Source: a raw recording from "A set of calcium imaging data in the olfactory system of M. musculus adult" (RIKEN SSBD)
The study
In vivo two-photon GCaMP imaging at several stages of the adult mouse olfactory system, comparing activity during nasal airflow (natural breathing, artificial sniffing or continuous flow) and during odors at several dilutions. Narrow strips were scanned at about 28 Hz to follow single sniff cycles.

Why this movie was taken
It is one odor trial from the olfactory bulb, in mitral/tufted cells (dendrites in glomeruli, inferred). The attached caption says ethyl hexanoate 1:100 with periodic airflow, one artificial sniff per 0.6 s (inferred). The file name says "Hex", and sister captions give "Hex" (hexanoic acid or hexanal) 1:100 with periodic or continuous flow, so odor and airflow are unsure. Both panels show the same 509 x 24 µm strip. Top, gray: GCaMP fluorescence. Bottom: dF/F against the mean of 47-52 s; black no change, red +30%, yellow +80%, white +150% or more, blue -25%, cyan -50%. 207 frames, 0.106 s apart, each the mean of 3 scans, cover 47.0-68.8 s of a 76 s recording. Odor onset, about 54 s, is inferred for the series, not logged. No breathing trace, motion correction or bleaching correction; detector offset not subtracted.

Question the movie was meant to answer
Does fluorescence along the strip change with airflow or around the presumed odor time, and if so where, when and in which direction?

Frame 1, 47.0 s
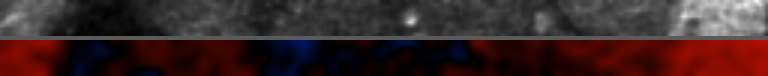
The strip crosses the glomerular layer of the olfactory bulb, where mitral and tufted cells spread dendritic tufts within glomeruli. Each glomerulus collects axons from sensory neurons carrying one receptor type, and their glutamate depolarizes the tufts, letting in the calcium that GCaMP reports. Periglomerular and short-axon cells restrain this drive, so a glomerulus can be excited or suppressed. Sensory neurons are thought to respond also to the mechanical push of air in the nose, so sniffing alone can pace the bulb (PMC7378796). The trial tests whether airflow, and then odor from about 54 s (inferred), moves calcium in each glomerulus.

Before the presumed odor, the tissue is already uneven. The brightly labelled neuropil at one end, probably a dense dendritic tuft, and the dimmer patch at the opposite end both sit roughly 15–20% above their own 47–52 s mean. The tissue between stays nearer its mean, up to 10% above it, with small patches slightly below. The dark gap beside the dimmer patch is probably a blood vessel or sparsely labelled tissue; the compact bright spots may be small cell bodies or dendrites in cross-section. The two ends may be near the crest of an airflow-driven cycle, but slow drift, bleaching or tissue motion could look the same in one frame.

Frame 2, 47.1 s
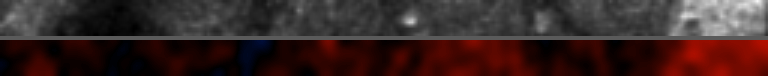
The two ends of the strip part ways within 0.1 s, as if calcium is already leaving one tuft while the other still holds it. The bright neuropil, probably a dendritic tuft, stays at roughly 15% above its mean, while the dimmer patch at the opposite end falls from a similar level to only a few percent above its own mean.

Pumps and exchangers must clear the ion and GCaMP must then release it, which typically takes a few tenths of a second, so a drop of about 10% in 0.1 s could be the start of that clearance. It spans most of the patch, which makes photon noise a poor explanation; a small shift of the brain remains possible. The middle stretch, including the tissue around the compact bright spot, becomes slightly and patchily brighter, by about 8%. If both ends are near the crest of one airflow cycle, the patch is ahead of the tuft, but two frames cannot tell sniff-paced input from slow drift.

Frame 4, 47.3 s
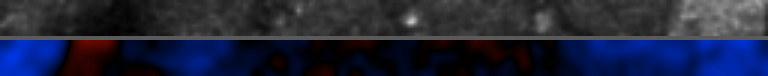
The tufts at both ends of the strip are probably losing calcium together, as expected when the sensory-neuron drive from one airflow pulse ends and pumps clear the ion. The bright tuft falls from roughly 15% above its mean, through the mean, to about 15% below it within 0.2 s. The dimmer patch goes below its mean about 0.1 s earlier and sinks to nearly 20% below, while the middle stretch returns close to baseline. This reversal argues against slow drift or bleaching; the ends may share a cycle with slightly different timing.

The speed is near the limit for GCaMP, so brain movement may contribute. The rim of the dark gap brightens slightly as the adjoining patch dims, and a faint spot appears in the middle stretch, as if the focal plane had shifted a little, although the tissue does not visibly slide sideways. A rebound repeating about every 0.6 s would favor airflow pacing, though motion tied to breathing could also repeat.

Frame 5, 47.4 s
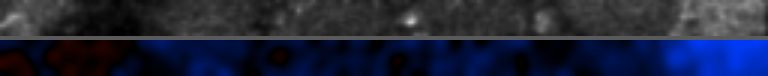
The two ends of the strip are now moving in opposite directions, as if each tuft follows its own phase of a shared rhythm. The dimmer patch recovers from nearly 20% below its mean to its mean, while the bright tuft sinks further, to roughly 20% below. The patch began falling about 0.1 s before the tuft and now turns upward first. If airflow paces both, sensory-neuron glutamate is probably starting to refill the patch's dendrites while calcium in the tuft is still being cleared. Glomeruli can differ in the timing of their input and local inhibition.

A trough 0.3–0.4 s after the opening high roughly fits half of a 0.6 s cycle, but one partial cycle cannot establish it. In the recovering patch a curved process stands out more sharply, which could mean calcium entering a dendrite or tissue moving back into focus. The middle stretch slips to about 5% below its mean.

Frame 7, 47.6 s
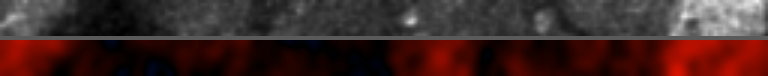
Calcium is probably re-entering the dendritic tufts at both ends of the strip, as a new airflow pulse makes sensory neurons release glutamate. The bright tuft climbs from about 20% below its mean to nearly 10% above it within 0.1 s, then to roughly 20% above. The dimmer patch reaches a similar level about 0.1 s earlier and then holds, so it leads on the rise as it did on the fall; the opposite movements I noted at 47.4 s now look like this small lag.

Both ends are back at their opening level after about 0.6 s, the rebound airflow pacing predicted. The tuft also rises faster than it fell, as expected when calcium enters quickly and is cleared more slowly. Its internal texture and the compact spots keep their positions, arguing against sideways motion, though not a rhythmic focus shift. The middle stretch rises only weakly, most around the compact bright spot, and one cycle is not yet proof.

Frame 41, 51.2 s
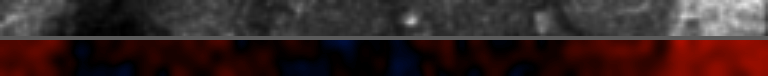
The bulb is still in a steady, probably airflow-paced rhythm before the presumed odor. A full cycle again lasts about 0.6 s, with the patch swinging roughly 15% and the tuft roughly 20% either side of its mean, as they did near 47.5 s, so neither adaptation nor bleaching has visibly weakened the input. The bright tuft loses calcium over 0.3–0.4 s and regains it in 0.2 s, repeating the fast-entry, slow-clearance shape.

Timing differs by place: the dimmer patch and the neuropil bordering the tuft, perhaps a separate glomerulus, bottom out and recover up to 0.1 s before the tuft. The middle stretch peaks as they fall and is lowest as they recover, so its weak changes probably form a small, late cycle of their own. Different input latencies or local inhibition could stagger these phases. The compact spots stay nearly constant while the tuft dims, arguing against a uniform focus shift, though uneven tissue motion remains possible.

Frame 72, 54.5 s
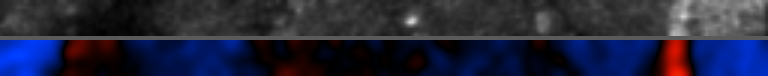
A narrow band of dendrites along the inner border of the bright tuft, about 15–20 µm wide, has probably begun responding to the odor, about 0.5 s after its presumed onset. Its calcium jumps from slightly below its mean to roughly 25–30% above it within 0.1 s, while the rest of the tuft and the dimmer patch fall to about 20% below theirs in the usual airflow-paced trough. One 0.6 s cycle earlier, at the same phase, this border was below its mean too, so the rhythm alone does not explain the rise.

Such a sharp boundary suggests that sensory axons of one receptor type are driving only part of what I treated as a single tuft, perhaps the edge of another glomerulus or a few dendrites. The dark hole beside the band and the compact spots keep their positions, making sideways motion unlikely. One frame cannot exclude a transient unrelated to odor; persistence through the next cycles would strengthen the case.

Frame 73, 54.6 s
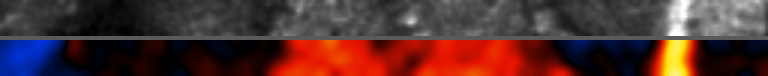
The odor has probably now recruited a second, broader set of glomeruli: mitral/tufted dendrites across nearly 200 µm of the middle stretch take up calcium together, rising from near their mean to about 30%, in places 40%, above it within 0.1 s. That far exceeds this tissue's weak, late cycle. The rise forms two lobes with a weaker seam near the compact bright spot, perhaps two neighbouring glomeruli receiving different receptor inputs; each would be about 75–90 µm across, close to the 78 µm median for mouse glomeruli (PMC12686850).

The border band, which led by about 0.1 s, climbs on to roughly 90–100%, so its jump was not a one-frame fluctuation. Earlier or stronger receptor drive could explain its lead. The rest of the tuft only returns to about its mean, as its airflow rhythm would predict, while the dimmer patch stays about 15–20% below, though it usually recovers first. Lateral inhibition or weakened input might delay it, but one frame cannot tell. Such different changes with the landmarks still in place make brain movement an unlikely cause.

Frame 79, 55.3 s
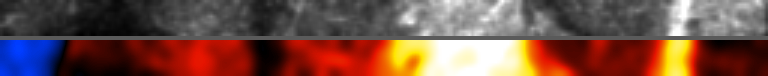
The odor response, as I read it, now separates neighbouring glomeruli by size and timing, and the next airflow pulse adds to it. The middle lobe nearer the tuft takes up the most calcium, reaching the 150% display limit by 54.8 s, decaying to about 90% by 55.2 s, then jumping back to nearly 150% within 0.1 s. The other lobe peaks near 80%, falls to about 20% and rebounds only slightly so far. This divergence supports two glomeruli with different receptor input. The dim neuropil between the dark gap and that weaker lobe, probably a third glomerulus, joins in, cresting at about 15% and now above 20%, against 6–8% before odor.

The border band instead stays near 90–115%, as if sustained receptor drive or slow clearance outlasts each pulse. The rest of the tuft keeps the size of its airflow swing but rides about 10% higher, from 32% above its mean to 9% below, so odor may add a little steady drive there too.

The dimmer patch misses its recovery and deepens to about 30% below its mean, rising only to about 20% below at the next pulse, which reads as suppression. Inhibition through periglomerular and short-axon cells could cause it, but so could reduced sensory input: in other mouse recordings, suppressed mitral/tufted calcium nearly always came with suppressed glutamate release (PMC8059884).

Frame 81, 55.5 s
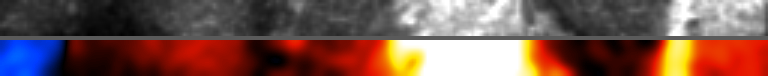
The same airflow pulse now reaches the bright tuft: its dendrites go from near their mean to roughly 30% above it within 0.1 s and hold there, about 0.1 s after the middle lobe jumped. Before odor the middle stretch cycled after the tuft, so odor drive has brought the lobe forward in the sniff cycle. The tuft's crest is well above its usual 18%, for the second pulse running; airflow still sets its rhythm, but a modest odor contribution is likely.

The strong middle lobe fills to above 150% almost edge to edge and stays there, with calcium still rising along its outer margin. Its boundaries barely move, as expected if receptor input is confined to one glomerulus. The display saturates, so its true peak is hidden. The weaker lobe reaches only about 25–30%, then begins to fade, so this pulse drives it far less. The neuropil beyond it, toward the dark gap, crests at a similar 27% slightly earlier.

The border band stays near 100%. The dimmer patch keeps only a shallow airflow ripple and is already sinking again, to about 25% below its mean, which strengthens suppression over delay.

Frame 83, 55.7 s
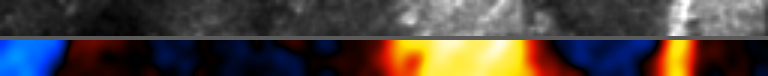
Calcium is draining from most dendrites as the airflow pulse passes, while the odor-driven glomeruli keep a raised floor. The strong middle lobe falls from above 150% to roughly 110% within 0.2 s, with oblique processes near its outer side staying brightest. The bright tuft drops from about 30% to its mean at close to its pre-odor pace, so clearance looks unchanged and only its level is raised. The neuropil between lobe and border band is already nearly 10% below its mean, keeping its lead over the tuft.

The border band also drains, from near 100% to about 70–80%, losing roughly as many points as the tuft but from a much higher floor. Since neighbouring dendrites dim quickly, slow GCaMP alone is unlikely to hold that floor up; sustained receptor input or dendritic firing is more probable, though calcium clearance may differ there.

The weaker lobe and the dim neuropil beyond it empty back to about their means, so this pulse left no standing excitation in them; receptor adaptation or growing local inhibition could explain how much less the weaker lobe took up than at first. The dimmer patch deepens to about 33% below its mean, consistent with continuing suppression.

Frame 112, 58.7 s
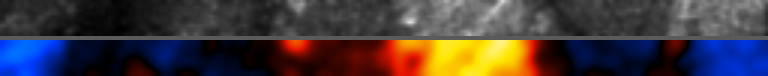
About 4.5 s after presumed odor onset, the glomeruli have taken different courses. The strong middle lobe still reaches about 150% or more at each airflow crest and drains only to about 80–100%; its crests have lost only about a tenth of their height, so its receptor drive has adapted little. The border band has lost its sustained response step by step, now swinging from near its mean to about 30% above. With the strong lobe persisting, bleaching or odor loss alone cannot explain this; receptor adaptation or growing local inhibition probably does.

The weaker lobe, emptied at 55.7 s, has refilled on every pulse since, to about 45–50%, and stays about 10% up at the trough. It peaks about 0.1 s after the strong lobe's jump. A compact spot at its edge reaches nearly 80% and holds near 40%, perhaps a tufted-cell body or dendrite. The dim neuropil toward the dark gap also pulses, cresting near 20% and emptying fully each time.

The tuft has come back down to its pre-odor swing, so its added rise lasted only about 2 s. The dimmer patch stays 15–30% below its mean, with about half its usual airflow ripple, consistent with lasting suppression.

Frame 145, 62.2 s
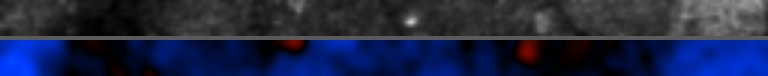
The odor drive to the glomeruli has largely ended, and the bulb is back in its airflow rhythm. The strong middle lobe pulsed until 60.3 s, then missed its next crest and drained to baseline by about 61.1 s; it now stays near or slightly below its mean. Its oblique process keeps a fading trace, and small structures at the edges of both lobes remain about 10–20% up, perhaps cells that clear calcium slowly. Odor removal is the likeliest cause, though its end is not logged.

The dimmer patch has regained nearly its full swing, from about 20% below its mean to 10% above, and again leads the tuft by 0.1 s. Its release as the lobe falls silent ties the suppression to odor. Lateral inhibition from the driven glomeruli would fit that, but so would a sensory input that the odor itself reduced. The neuropil between lobe and tuft now crests at about 15%, locally 25%, above its 10% before odor, while the tuft reaches only 5–10%, lower than before odor, and sinks to nearly 30% below. That lower level and the weaker lobe's sag of 10–15% could reflect lingering inhibition, adaptation or bleaching.

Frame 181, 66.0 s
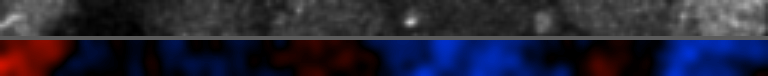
The glomeruli have recovered unequally from the odor: most follow airflow again, but the one driven hardest is now depressed. The strong middle lobe stays about 10–15% below its mean through the whole cycle, with almost no crest as its neighbours fill. Adapted sensory input, presynaptic inhibition of the axon terminals or an after-hyperpolarization of the dendrites could each cause this; the movie cannot choose. The sharp edge beside the weaker lobe makes uniform bleaching an unlikely sole cause.

The weaker lobe has reversed its 62.2 s sag, cresting roughly 10% above its mean and peaking about 0.1 s after the tuft, so bleaching alone does not explain that sag. The dim neuropil toward the dark gap, which odor excited only modestly, also sits slightly low, at its mean to 10% below, so the size of the odor response alone does not predict which tissue ends up depressed. The dimmer patch now swings from about 15% below its mean to 20% above, consistent with full release from suppression, and still leads. The tuft crests at about 10% and drains to about 27% below: a nearly normal swing on a lowered level, from slow drift or bleaching or mild lingering inhibition. The small structures that stayed raised at the lobe edges have lost their excess calcium, as slow clearance would predict.

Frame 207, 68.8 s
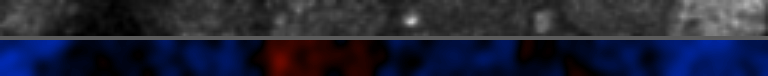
The bulb ends the movie still paced by airflow, with the strong middle lobe still depressed about 8 s after its odor response ended. That lobe stays below its mean through the whole 0.6 s cycle, yet ripples from about 15% below to about 5% below, cresting 0.1 s after the tuft. Some airflow input therefore probably still reaches its dendrites, which softens my 66.0 s reading of almost no crest. A lowered floor under a small, late ripple suggests less tonic input or an after-hyperpolarization more than complete input block.

The weaker lobe ripples just as late but hardly falls below its mean, staying 0–13% above it. Opposite offsets in neighbours rule out uniform bleaching as the sole cause; rebound excitability or local focus drift could contribute.

The dimmer patch still leads, swinging from about 15% below to 20% above, and the tuft from about 25% below to 15% above, filling in 0.2 s and draining more slowly. Both rhythms have outlasted the odor response, supporting airflow as their drive, though without a breathing trace this remains inferred.

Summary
In each glomerulus, sensory axons carrying one receptor type excite mitral/tufted dendrites, while local interneurons restrain them. Calcium entry, reported by GCaMP, therefore shows the balance of drive and inhibition. Before odor (47–54 s), the tuft and the dimmer patch at opposite ends of the strip filled and emptied every 0.6 s, roughly 15–20% either side of their means, probably paced by airflow. At 54.5 s a narrow band bordering the tuft took up calcium, followed at 54.6 s by two middle lobes and at 54.7 s, weakly, by the neuropil beside the dark gap. The strong lobe pulsed for about 6 s, with crests at or above the 150% display limit that weakened only slowly. The weaker lobe responded less, and the border band lost its sustained response by 58.7 s. The tuft kept its airflow swing, lifted by about 10% for 2 s, while the patch was suppressed to 15–30% below its mean. The main response collapsed near 60.5 s, with a faint trace on one side of the strong lobe until about 62.3 s. Airflow rhythm then continued, but the strong lobe remained about 10% below its mean.

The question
Largely answered. Fluorescence clearly changes around the presumed odor time, and differently by place. It rises in the border band (54.5 s), both middle lobes (54.6 s) and slightly in the neuropil beside the gap, falls in the dimmer patch (54.6 to about 60.6 s), and briefly lifts the tuft. A 0.6 s rhythm is clear at both ends before odor and afterward, and continues in the strong lobe during the response. Sister trials from apparently the same tissue support airflow as its source: before odor the patch swings about 16% either side of its mean in the periodic-flow trials but under 1% in two continuous-flow trials, and the tuft about 20% against 2–3%. There is still no breathing trace, and tissue motion tied to airflow is not fully excluded, though sideways shifts here stay well under a micrometre. In the “Hex” sister trials the weaker lobe and the neuropil beside the tuft respond far more strongly, so this trial probably used a different odor. Timing is unlogged, and one trial without a clean-air control cannot prove odor causation.

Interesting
1. The tissue with the largest airflow swing was not the tissue most excited by odor: the tuft rose only briefly and the patch was suppressed. The patch was suppressed in all four sister trials too. Suppression is fairly certain, its mechanism is not: lateral inhibition is possible, but in mouse glomeruli imaged for both glutamate and calcium, suppression nearly always reflected reduced glutamate (PMC8059884). Imaging sensory terminals and mitral/tufted dendrites together, with local GABA-receptor block, would test it.

2. The patch led the tuft by about 0.07–0.09 s before odor and again afterward, while the strong lobe lagged by about 0.1 s before odor but filled ahead of the tuft once odor arrived. Receptor latency or inhibition could set a resting phase for each glomerulus that odor drive then shifts. Confidence is moderate, because the lags are about one averaged frame. The original 28 Hz scans, several airflow rates and a breathing trace would test it.

3. After odor, the strong lobe fell below its mean while the weaker lobe dipped, then rose slightly above its own. Activity-dependent depression alone does not explain this: in the sister trials the weaker lobe, driven much harder, again ended near its mean, and the neuropil beside the dark gap sank after only moderate excitation. The after-effect may instead be a property of each glomerulus and its input, though focus may have drifted. Varying concentration and duration, with a structural reference dye and longer recovery, would test it.

